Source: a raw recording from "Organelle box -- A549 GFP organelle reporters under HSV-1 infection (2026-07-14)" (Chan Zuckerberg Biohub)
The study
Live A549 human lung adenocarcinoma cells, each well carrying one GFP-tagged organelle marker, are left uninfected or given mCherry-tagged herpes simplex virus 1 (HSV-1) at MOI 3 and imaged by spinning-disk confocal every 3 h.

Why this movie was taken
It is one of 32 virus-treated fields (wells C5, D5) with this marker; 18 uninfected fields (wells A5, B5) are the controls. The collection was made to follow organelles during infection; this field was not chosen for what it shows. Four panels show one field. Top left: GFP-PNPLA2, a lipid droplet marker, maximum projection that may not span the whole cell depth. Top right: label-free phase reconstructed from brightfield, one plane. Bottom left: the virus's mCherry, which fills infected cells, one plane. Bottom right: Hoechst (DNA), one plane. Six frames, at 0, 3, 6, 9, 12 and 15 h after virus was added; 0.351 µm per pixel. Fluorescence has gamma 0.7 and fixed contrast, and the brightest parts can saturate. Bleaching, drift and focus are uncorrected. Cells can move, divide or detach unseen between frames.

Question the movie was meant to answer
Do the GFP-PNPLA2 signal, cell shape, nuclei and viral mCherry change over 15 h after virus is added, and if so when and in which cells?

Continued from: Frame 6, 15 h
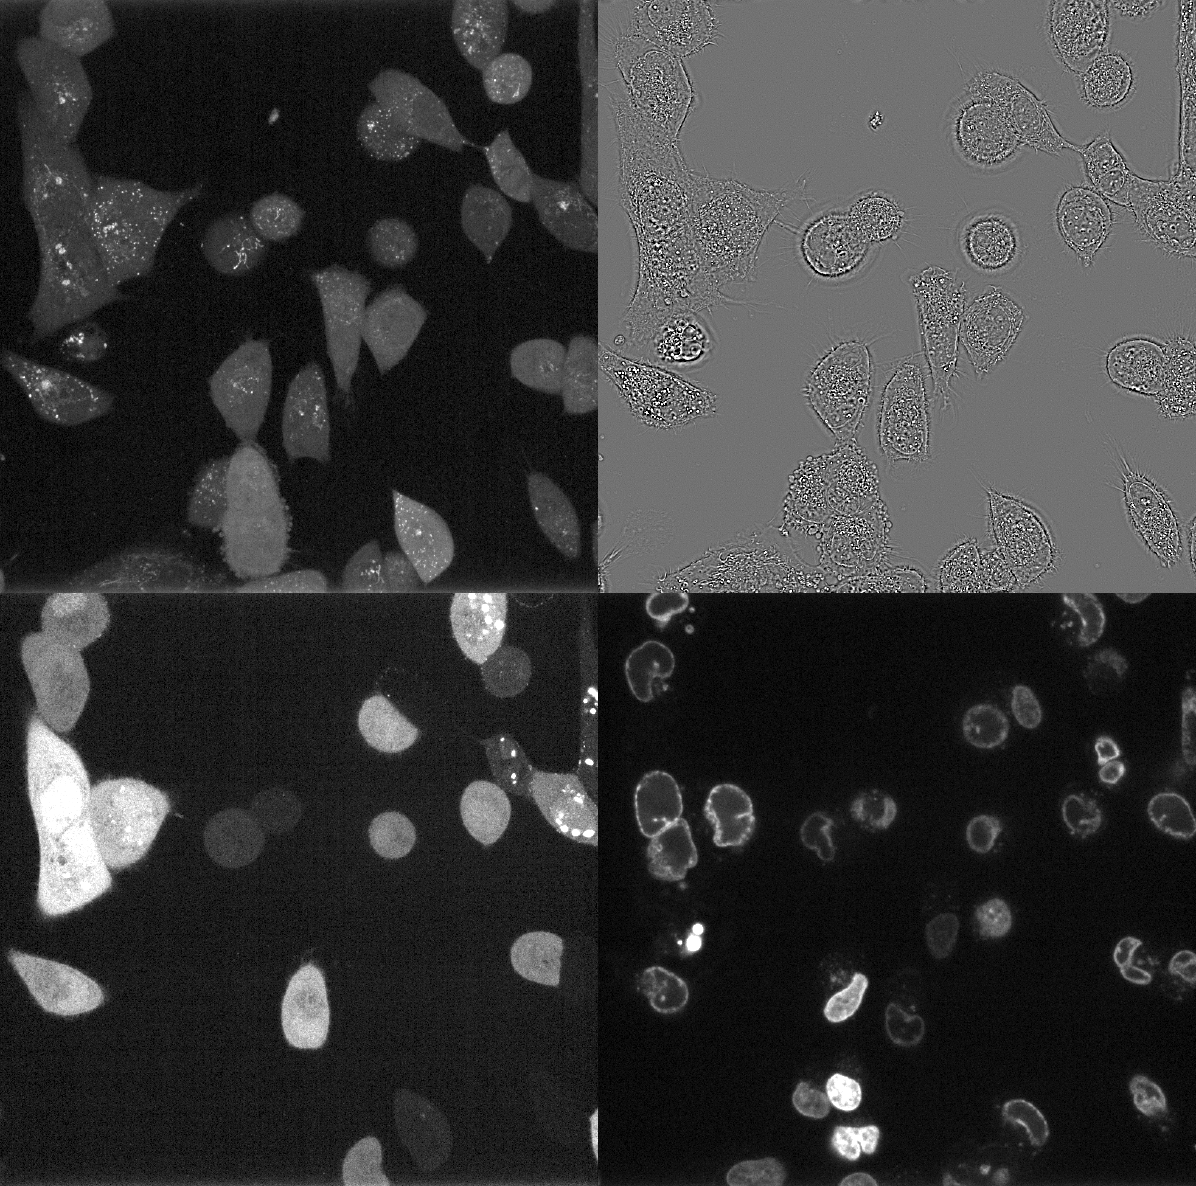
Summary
PNPLA2 is a lipase that acts at lipid droplets; its GFP tag shows where the enzyme sits, not its activity or how much fat is stored. At 0 h it marked puncta over a diffuse pool that varied between cells, and a few cells were already rounded, blebbed or had compact nuclei. At 3 h many cells had fewer or dimmer puncta, as in uninfected fields, and none expressed detectable mCherry. By 6 h a minority were weakly positive and several more carried traces, many with DNA drawn to the nuclear rim, probably by viral replication compartments pushing chromatin outward. By 9 h expression was widespread, and signal deepened through 12 and 15 h, with late entrants still appearing. Rim-like DNA preceded detectable mCherry in a few cells. Cells retracted throughout, positive and negative alike, from about 52 to 31% of the field, although some re-spread or extended points. PNPLA2 remained mixed, and several cells with bright nuclei stayed mCherry-negative.

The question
Yes for three of the four readouts. Viral mCherry is absent at 0 and 3 h, first detectable at 6 h, widespread at 9 h and stronger by 15 h, but unsynchronised. Nuclear change is clear from 6 h, mainly in cells that are or become positive; three uninfected fields show almost no such rims. Cell shape changes as well: covered area fell by about 40 to 50% over 15 h in this and two other virus-treated fields, but rose by about 20 to 50% in the three uninfected ones. Retraction is thus probably viral at the population level, although it begins before mCherry and includes negative cells, and an individual round cell cannot be assigned. PNPLA2 gives no clear viral response: bright puncta become sparser by about 60% here and in uninfected fields alike, and cells vary. In other work HSV-1 raised droplet numbers in astrocytes by 8 h (PMC8280141); no such rise appears in these puncta. Focus, bleaching and cell turnover limit this reading, and few fields were compared.

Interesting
1. Rim-like DNA appears before mCherry in the small bottom cell (rim at 9 h, faint mCherry from 12 h) and probably the mid-field cell (6 h, positive at 9 h). The teardrop cell already had a trace of mCherry with its rim at 6 h. Replication may begin before the reporter is detectable. I am fairly confident of the order in the bottom cell, less of the cause; ICP8 labelling and a replication inhibitor would test it.

2. Bright mCherry bodies sit in the top and right-edge cells from 9 h, granular at 6 h, and small dots appear at 12 h in two cells beside the right-edge cell, growing by 15 h. They could be reporter aggregates or lysosomes holding mCherry, perhaps taken up from other cells. The bodies are clear and apart from the PNPLA2 structures, their identity uncertain; LAMP1 staining and co-culture with unlabelled cells would test it.

3. Two cells with different PNPLA2 levels touch at the left at 3 h; from 6 h two nuclei there share one even pool of PNPLA2 and mCherry. Virus-induced fusion would explain this, but overlap or an unseen rearrangement could too. Confidence is moderate to low; faster imaging with a membrane marker would test it.

4. Several high-PNPLA2 cells keep bright nuclei and no detectable mCherry to 15 h, although one small cell becomes positive. Across three virus-treated fields the link between PNPLA2 level and mCherry is weak and inconsistent, so tag expression, cell state or chance could explain it. Confidence is low; follow initial GFP and mCherry onset cell by cell across all 32 virus-treated fields, then vary PNPLA2 expression.

